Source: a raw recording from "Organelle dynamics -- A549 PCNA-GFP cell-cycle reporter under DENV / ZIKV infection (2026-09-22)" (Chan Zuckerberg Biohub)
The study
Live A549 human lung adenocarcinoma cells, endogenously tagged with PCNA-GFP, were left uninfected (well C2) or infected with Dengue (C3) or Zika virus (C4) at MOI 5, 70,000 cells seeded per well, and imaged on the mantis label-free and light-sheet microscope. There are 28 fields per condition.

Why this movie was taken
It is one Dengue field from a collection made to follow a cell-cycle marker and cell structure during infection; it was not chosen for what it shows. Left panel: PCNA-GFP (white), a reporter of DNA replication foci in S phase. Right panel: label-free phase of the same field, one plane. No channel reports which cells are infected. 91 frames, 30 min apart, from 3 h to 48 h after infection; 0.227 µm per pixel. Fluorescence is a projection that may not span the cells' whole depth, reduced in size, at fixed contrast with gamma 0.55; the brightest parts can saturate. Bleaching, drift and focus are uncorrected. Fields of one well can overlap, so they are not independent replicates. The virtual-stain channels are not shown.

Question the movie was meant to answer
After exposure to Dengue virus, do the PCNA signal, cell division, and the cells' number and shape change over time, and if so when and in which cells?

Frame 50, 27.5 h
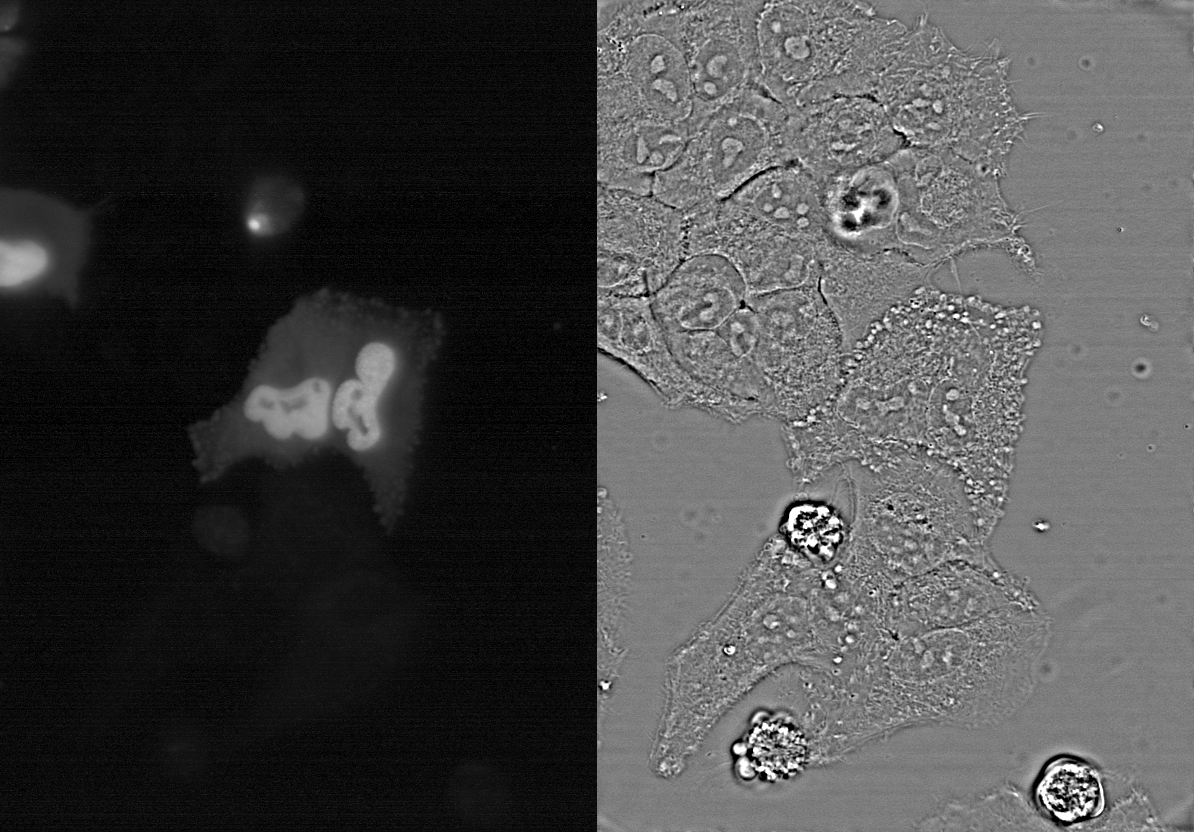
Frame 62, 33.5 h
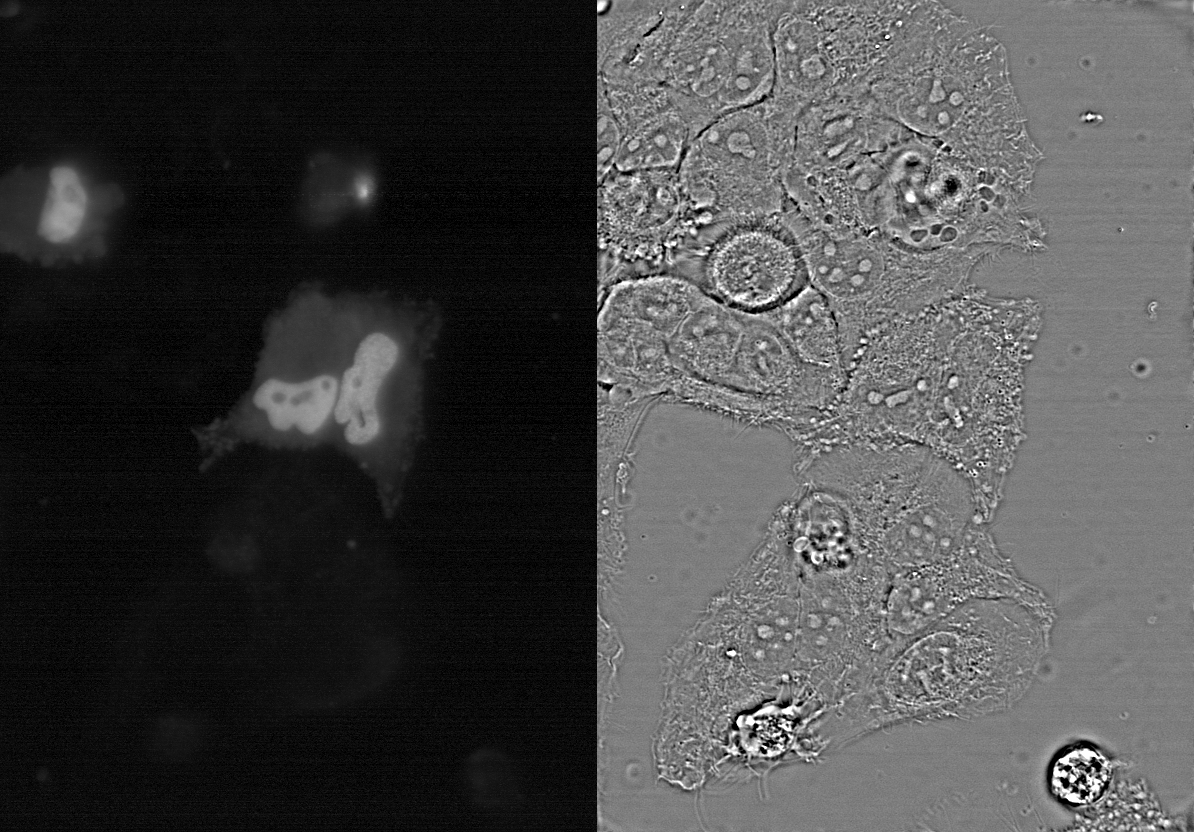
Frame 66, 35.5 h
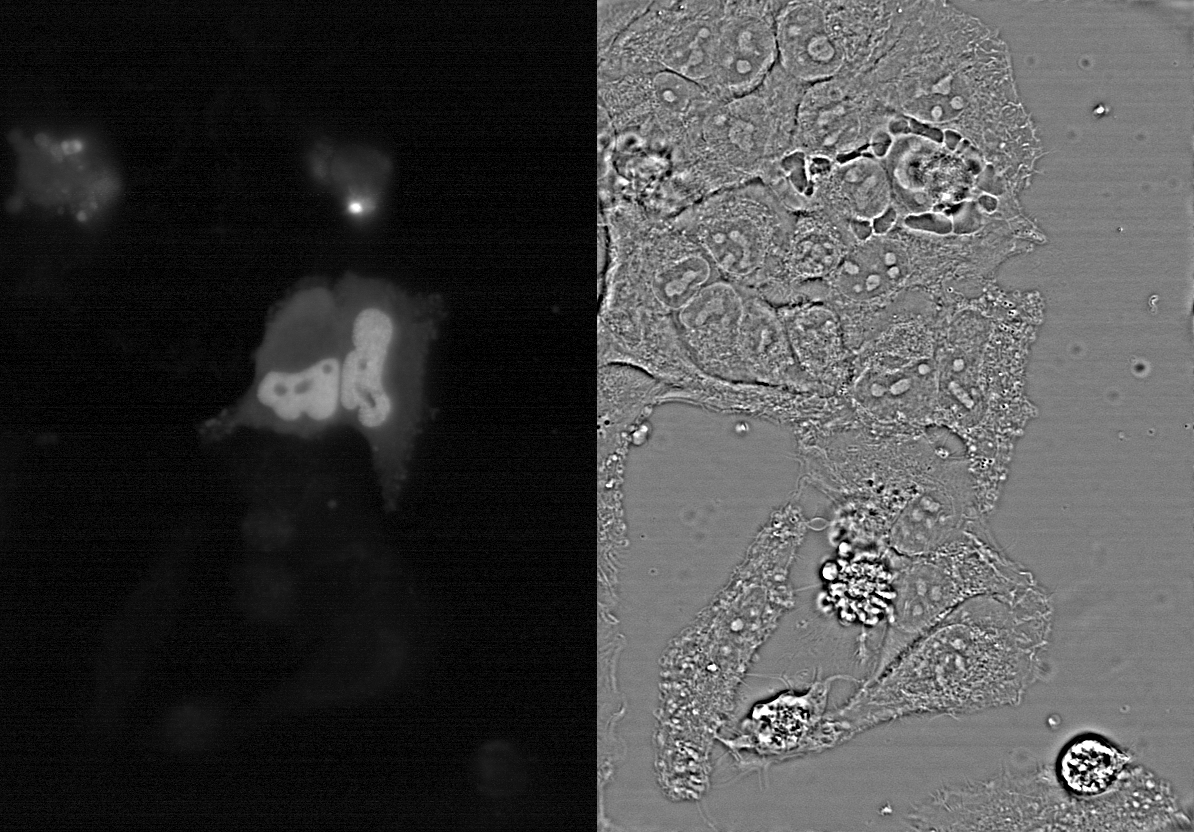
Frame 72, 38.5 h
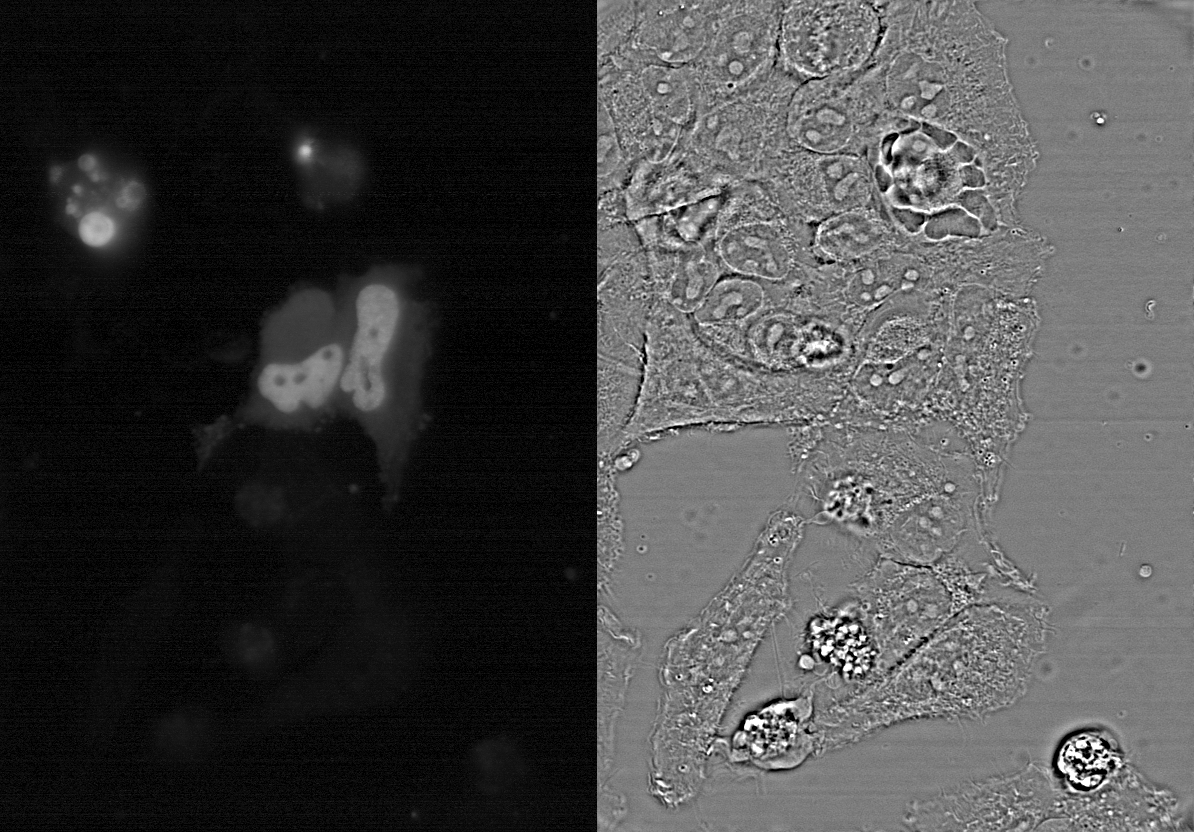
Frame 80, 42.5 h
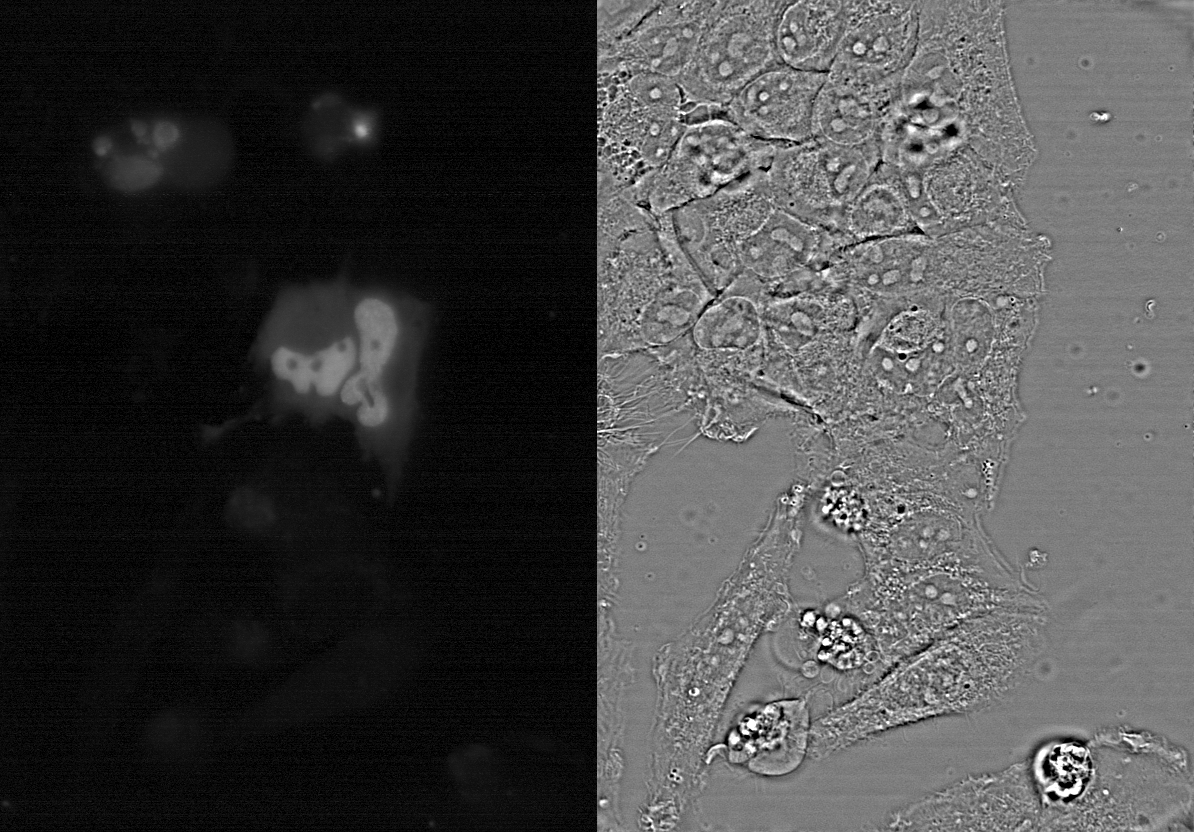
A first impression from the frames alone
A large, smooth-edged juxtanuclear dome sits in the cytoplasm, cupped by the lobed nucleus. Seen: from about 24.5 h a rounded area beside this nucleus is more evenly and brightly filled with PCNA-GFP than the thin cytoplasm around it. By 35-46 h it has a distinct border and is nearly as large as the nucleus, whose near side curves around it. Earlier notes do not explain it. Established: flaviviruses remodel ER and cytoskeleton near the nucleus, and Zika in particular can gather these into a perinuclear zone that indents nuclei. Inference: it could be such a compartment, an expanded centrosomal or ER region, or just the thick contracted cell body above a thin lamella or over its sister.

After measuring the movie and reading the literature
A dented nucleus cups a granule-packed zone
In one tagged cell of the dengue well, a mound of cytoplasm beside the dented nucleus holds a round, granule-packed zone for about 12 hours before the cell dies; a looser version of this layout was seen in an uninfected cell, so one cell cannot tie it to the virus.

What could not be tested comes first: no volume, infection marker or organelle stain is in this movie, so cause is open. Everything below is one tagged cell.

The cell is one of two sisters born at about 12.5 h in the dengue well. Above its lobed nucleus, cytoplasmic PCNA-GFP is 1.6-2.7 times that of its sister's cytoplasm, and by 33.5-35.5 h the area has a distinct edge. Nuclear glow does not explain it: empty pixels equally far from the nuclei read about zero. The first reader saw this correctly, with two corrections.

First, the dome gains an edge rather than signal: 79 at 24.5 h, 67 at 45.5 h. The sisters' joint footprint falls 36%, while mean cytoplasmic signal holds at 43-55. A soluble protein in a taller, narrower cell body would look like this, and the projection alone could make thickness look like a compartment. But total cytoplasmic signal also falls 46% and nuclear 41%, so thickening is inferred, not shown.

Second, the dome is not uniform inside. Phase, a separate single plane, shows a granule-packed oval 12-14 um long against the nucleus and, for several hours, a granule-free crescent beyond it. PCNA is lower in the granular zone than in the crescent in 2 of 5 frames and higher in 3 of 5: no consistent enrichment.

The nucleus curves around the zone, yet a notch of 1.4-2.7 um existed by 20.5-24.5 h, before the edge, and deepened modestly after 41 h in an approximate measurement. The cell dies at 47-48 h.

The resemblance to print is close. Zika viroplasms bend the nucleus into a bean shape, and DENV-2 forms similar viroplasms by 48 h (PMC8699624); in A549, West Nile and Zika gather replication vesicles and mitochondria on one side of the nucleus (PMC13288479). An untagged neighbour holds a rimmed body beside a crescent nucleus, though it could be a cell-in-cell. One Zika nucleus is C-shaped, but its granules are not confined to the hollow.

Counts do not support a viral link. The strict form appears in 1 of 10 tagged dengue objects, 0 of 1 Zika and 0 of 9 uninfected, scored unblinded at one time. A looser form, a concave nucleus facing a granular zone, is clear in one of two uninfected movies, coarser and less rimmed. Concave nuclei with vimentin in the hollow occur in uninfected cancer cells (PMC11647624).

I favour non-viral organelle gathering in a retracting cell (about 55%) over a dengue replication compartment (about 33%). Volumes, dsRNA, ER and vimentin stains and blinded counts over all 28 fields per well would decide. The record does not describe it, and the viral version would be a known kind.

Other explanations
1. Flavivirus replication compartment (viroplasm, aggresome-like cluster), about 33%. For: dengue well at MOI 5; place, time and bean-shaped nucleus match published DENV-2 viroplasms at 48 h; rimmed untagged neighbour. Against: infection of this cell unknown; 1 of 10 tagged dengue objects; loose layout in C2.
2. Organelle collapse tied to coming death, about 8%. For: death at 47-48 h. Against: begins about 12 h earlier. Other dying cells were not scored for it.
3. Engulfed or overlapping cell, about 4% here. For: crescent host nuclei occur in cell-in-cell events. Against: GFP fills the zone (60-80), no nucleus or nucleoli seen in it; a labelled or thin overlapping part is not excluded. For the untagged neighbour this rival stays open.
4. Projection or display effect: the projection can make thickness look like brightness and may well produce the dome itself; it cannot produce the granular zone, which is seen in a separate single phase plane, though a change of focus could alter its rim. Saturation and nuclear glow rejected; bleaching affects the trend, not the local contrast.

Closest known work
Nearest: PMC8699624 (opened, passages): Zika viroplasm in SNB19 astrocytoma cells, one compact compartment beside a nucleus 'typically distorted into a concave bean-like shape'; DENV-2 forms similar ones, mature at 48 h. Same: place, nuclear shape, timing. Differs: infected, stained cells; here no viral or ER stain, live A549. Left as new: only the label-free time course in one cell up to its death.
PMC13288479 (opened, passages): West Nile and Zika replication vesicles and mitochondria cluster on one side of the nucleus in A549 with a vimentin cage by 30 h. Differs: not dengue; stained.
PMC10754076 (opened, passages): ER converges into perinuclear compartments, live in Zika; also stated for DENV.
PMC12968617 (opened, passages): DENV-2 compacts vimentin near the nucleus, U2OS, 48 h.
PMC11647624 (opened, passages): vimentin gathers at nuclear concavities in uninfected cancer cells; a non-viral route.
PMC9640912 and PMC11166935: seen in search only.

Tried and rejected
Nuclear solidity across six movies: below 0.90 in 15 of 16 late objects in the main movie, 19 of 43 in C2_0178, 4 of 32 in C3_0049; mostly merged or repeated nuclei, so not used as a rate, but it gives no support to a dengue-specific shape. Single-frame count: 1 of 10 dengue, 0 of 9 control, unblinded, uninformative; the detector missed several cells. f86 'smooth' and some 'lamella' discs fell outside the cell or near the nucleus and were not used. First notch script failed. My first draft said PCNA is lower in the granular zone; that holds in 2 of 5 frames only and is withdrawn.

